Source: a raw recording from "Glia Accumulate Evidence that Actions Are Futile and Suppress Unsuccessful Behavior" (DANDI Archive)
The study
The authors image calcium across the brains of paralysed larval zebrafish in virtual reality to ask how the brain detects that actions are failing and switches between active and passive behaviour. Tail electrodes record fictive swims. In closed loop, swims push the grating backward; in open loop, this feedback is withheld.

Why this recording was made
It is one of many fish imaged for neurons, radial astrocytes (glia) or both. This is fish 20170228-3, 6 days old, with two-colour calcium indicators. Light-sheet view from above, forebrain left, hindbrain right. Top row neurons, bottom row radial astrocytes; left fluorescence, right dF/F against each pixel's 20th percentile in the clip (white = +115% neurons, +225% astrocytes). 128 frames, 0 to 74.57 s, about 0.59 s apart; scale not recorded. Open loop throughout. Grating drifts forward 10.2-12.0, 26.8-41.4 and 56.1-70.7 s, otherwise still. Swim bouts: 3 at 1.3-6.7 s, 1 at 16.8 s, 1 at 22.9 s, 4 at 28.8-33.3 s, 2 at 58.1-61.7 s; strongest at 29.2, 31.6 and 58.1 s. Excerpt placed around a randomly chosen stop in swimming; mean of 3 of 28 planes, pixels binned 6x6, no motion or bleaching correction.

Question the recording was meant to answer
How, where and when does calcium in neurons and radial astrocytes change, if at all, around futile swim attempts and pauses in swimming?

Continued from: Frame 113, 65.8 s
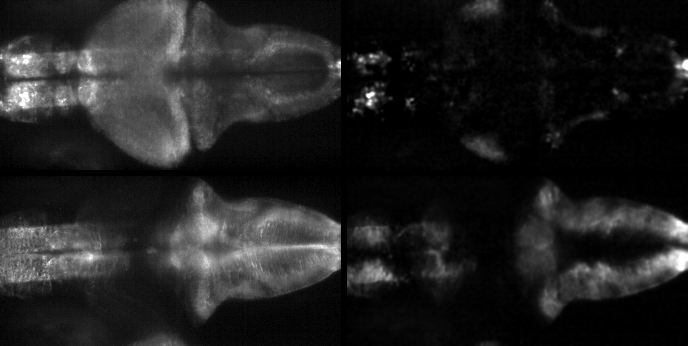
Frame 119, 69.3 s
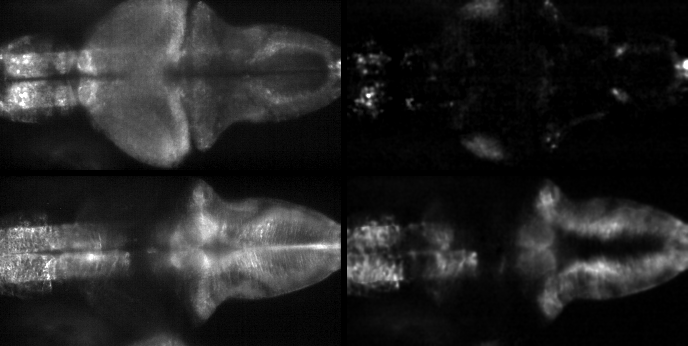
The hindbrain's radial astrocytes repeat the turnover of the first response: their oldest calcium is being cleared while the proximal parts of their processes are still filling. The caudal ends, brightest at 65.8 s, dim steadily, and the outer margin softens. The striated inner edge brightens, narrowing the dark core, and faint signal begins to bridge the two sides caudally. This moving peak fits release progressing toward the midline, with slower proximal kinetics as an alternative. The repeat is not uniform: the lateral cerebellar patches level off at roughly half their first height, while the inner mid-hindbrain matches its own. The cerebellar glia may still be refractory or may receive less drive.

Glia in the forebrain and at the rostral tectal border keep rising as forebrain neurons dim, further evidence against bleed-through. Their straight caudal borders match the resting fluorescence, so they probably mark a labelling or imaging limit rather than a limit to the response.

The fish remains passive under drift, which still holds the lateral tectum active. The curved lateral hindbrain neuronal bands weaken to about half of their strength at 64 s but are still visible at 69.3 s, while the paired medullary clusters keep climbing. The bands therefore follow early passivity most strongly without ending with it.

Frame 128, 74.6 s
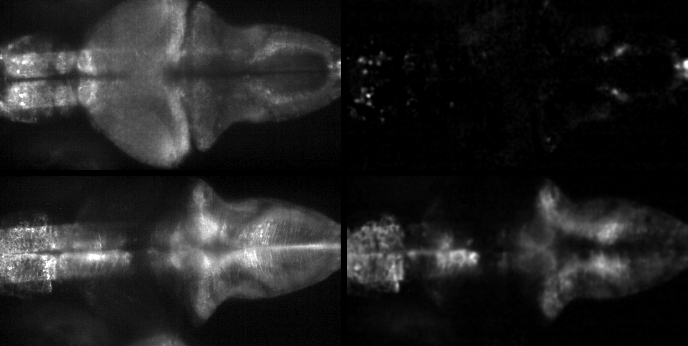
The hindbrain's radial astrocytes pass from filling into recovery, again unevenly. Calcium drains fastest from the caudal ends, nearly dim by 74.6 s, and from the outer margin, while at mid-hindbrain the inner ends of the processes stay bright and keep advancing. Signal beside the midline there is still climbing at the end of the clip, to about twice the highest level of the first cycle, so calcium comes nearer the cell bodies this time, perhaps because the processes were not fully reset. Distal stores probably release and clear first, as after the first swim series. The lateral cerebellar patches fade slowly, forebrain glia begin to decline, and the paramedian tectal focus, strongest on one side, sharpens by 71.0 s and persists, again late.

The drift ends at 70.7 s, and the lateral tectal neuropil is almost dark by 72.8 s, matching its earlier dependence on motion. The curved lateral hindbrain bands drop at the same time, then patches on both sides flicker back around 74 s without a bout, like earlier spontaneous activity. The paired medullary clusters stop climbing, one holding and one dimming slightly, and neurons near the spinal cord stay active.

Two strong, futile series were each followed by a glial rise, inward spread and a pause, but with the grating now still, continued passivity no longer tests glial suppression.

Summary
In this larval brain, visual motion drives the tectum, motor circuits turn that drive into swimming, and radial astrocytes respond on a slower timescale. A brief drift (10.2-12.0 s) lit the tectum, and faintly a pair of medullary clusters, without swimming or a glial response. Three early bouts and the 16.8 s bout, made with the grating still, also failed to recruit hindbrain glia visibly. Sustained drift from 26.8 s evoked strong futile bouts and bright cerebellar, hindbrain and forebrain neurons by 30.5 s. From about 31.7 s, astrocyte calcium rose bilaterally in the lateral hindbrain, and swimming stopped after 33.3 s while drift continued. The signal spread inward (36.4 s), with forebrain and rostral tectal glia rising later, and was still fading at 54.0 s. During the second long drift, bouts at 58.1-61.7 s were followed by a similar glial cycle from about 61.1 s, about half as strong in the lateral cerebellum but reaching nearer the midline at mid-hindbrain. Lateral hindbrain neuronal bands switched on straight after the last bout both times and weakened through the pause; medullary clusters climbed for as long as drift continued. Glial calcium was only partly recovered at 74.6 s.

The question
Partly answered. Timing and place are clear: motor-region neurons brighten with strong futile bouts and mostly fade within seconds, whereas hindbrain astrocytes rise about 3 s after the first strong bout, laterally first, and stay elevated for 20 s or more (31.7-54.0 s; repeated from 61.1 s). Two neuronal groups are active during the pauses: lateral hindbrain bands (from 34.1 s and 62.2 s) and medullary clusters (from about 36 s and 64.6 s). Drift alone (10.6-13.5 s) and the early still-grating bouts gave no comparable glial rise. Causation is unresolved. There are only two strong series, no closed-loop comparison and no manipulation, so effort cannot be separated from failure. The second glial rise began around or before the last bout, which permits suppression but does not show it.

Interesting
1. Astrocyte calcium starts in the lateral rim and moves toward the midline over several seconds, while outer and caudal parts clear first (36.4, 74.6 s). Distal processes may receive the drive and pass calcium inward, as mouse astrocytes can (PMC11089000). The pattern is repeated; the mechanism is uncertain. Faster imaging of sparsely labelled single astrocytes, with store release blocked, would test it.

2. Lateral hindbrain bands and medullary clusters behave differently (34.6, 41.7 s). The bands, which appear as swimming ends, fit the swim-suppressing lateral medulla (PMC12265949). The clusters ramp under drift without swimming, rose weakly before glia did (12.3, 58.1 s) and decline or level off once drift stops, so they may store visual motion rather than sustain passivity. I am confident of the timing, not the identities. Transmitter markers, and drift pulses with and without glial silencing, could separate these.

3. Glia recover and repeat unevenly: the caudal hindbrain clears early, while the lateral cerebellar patches fade slowly (54.0 s) and respond at about half strength the second time (69.3 s). Regional noradrenergic input, calcium clearance or refractoriness may differ. I am moderately sure, since dF/F depends on resting fluorescence. Uniform optogenetic activation of astrocytes, repeated at set intervals with noradrenaline-sensor imaging, would distinguish them.

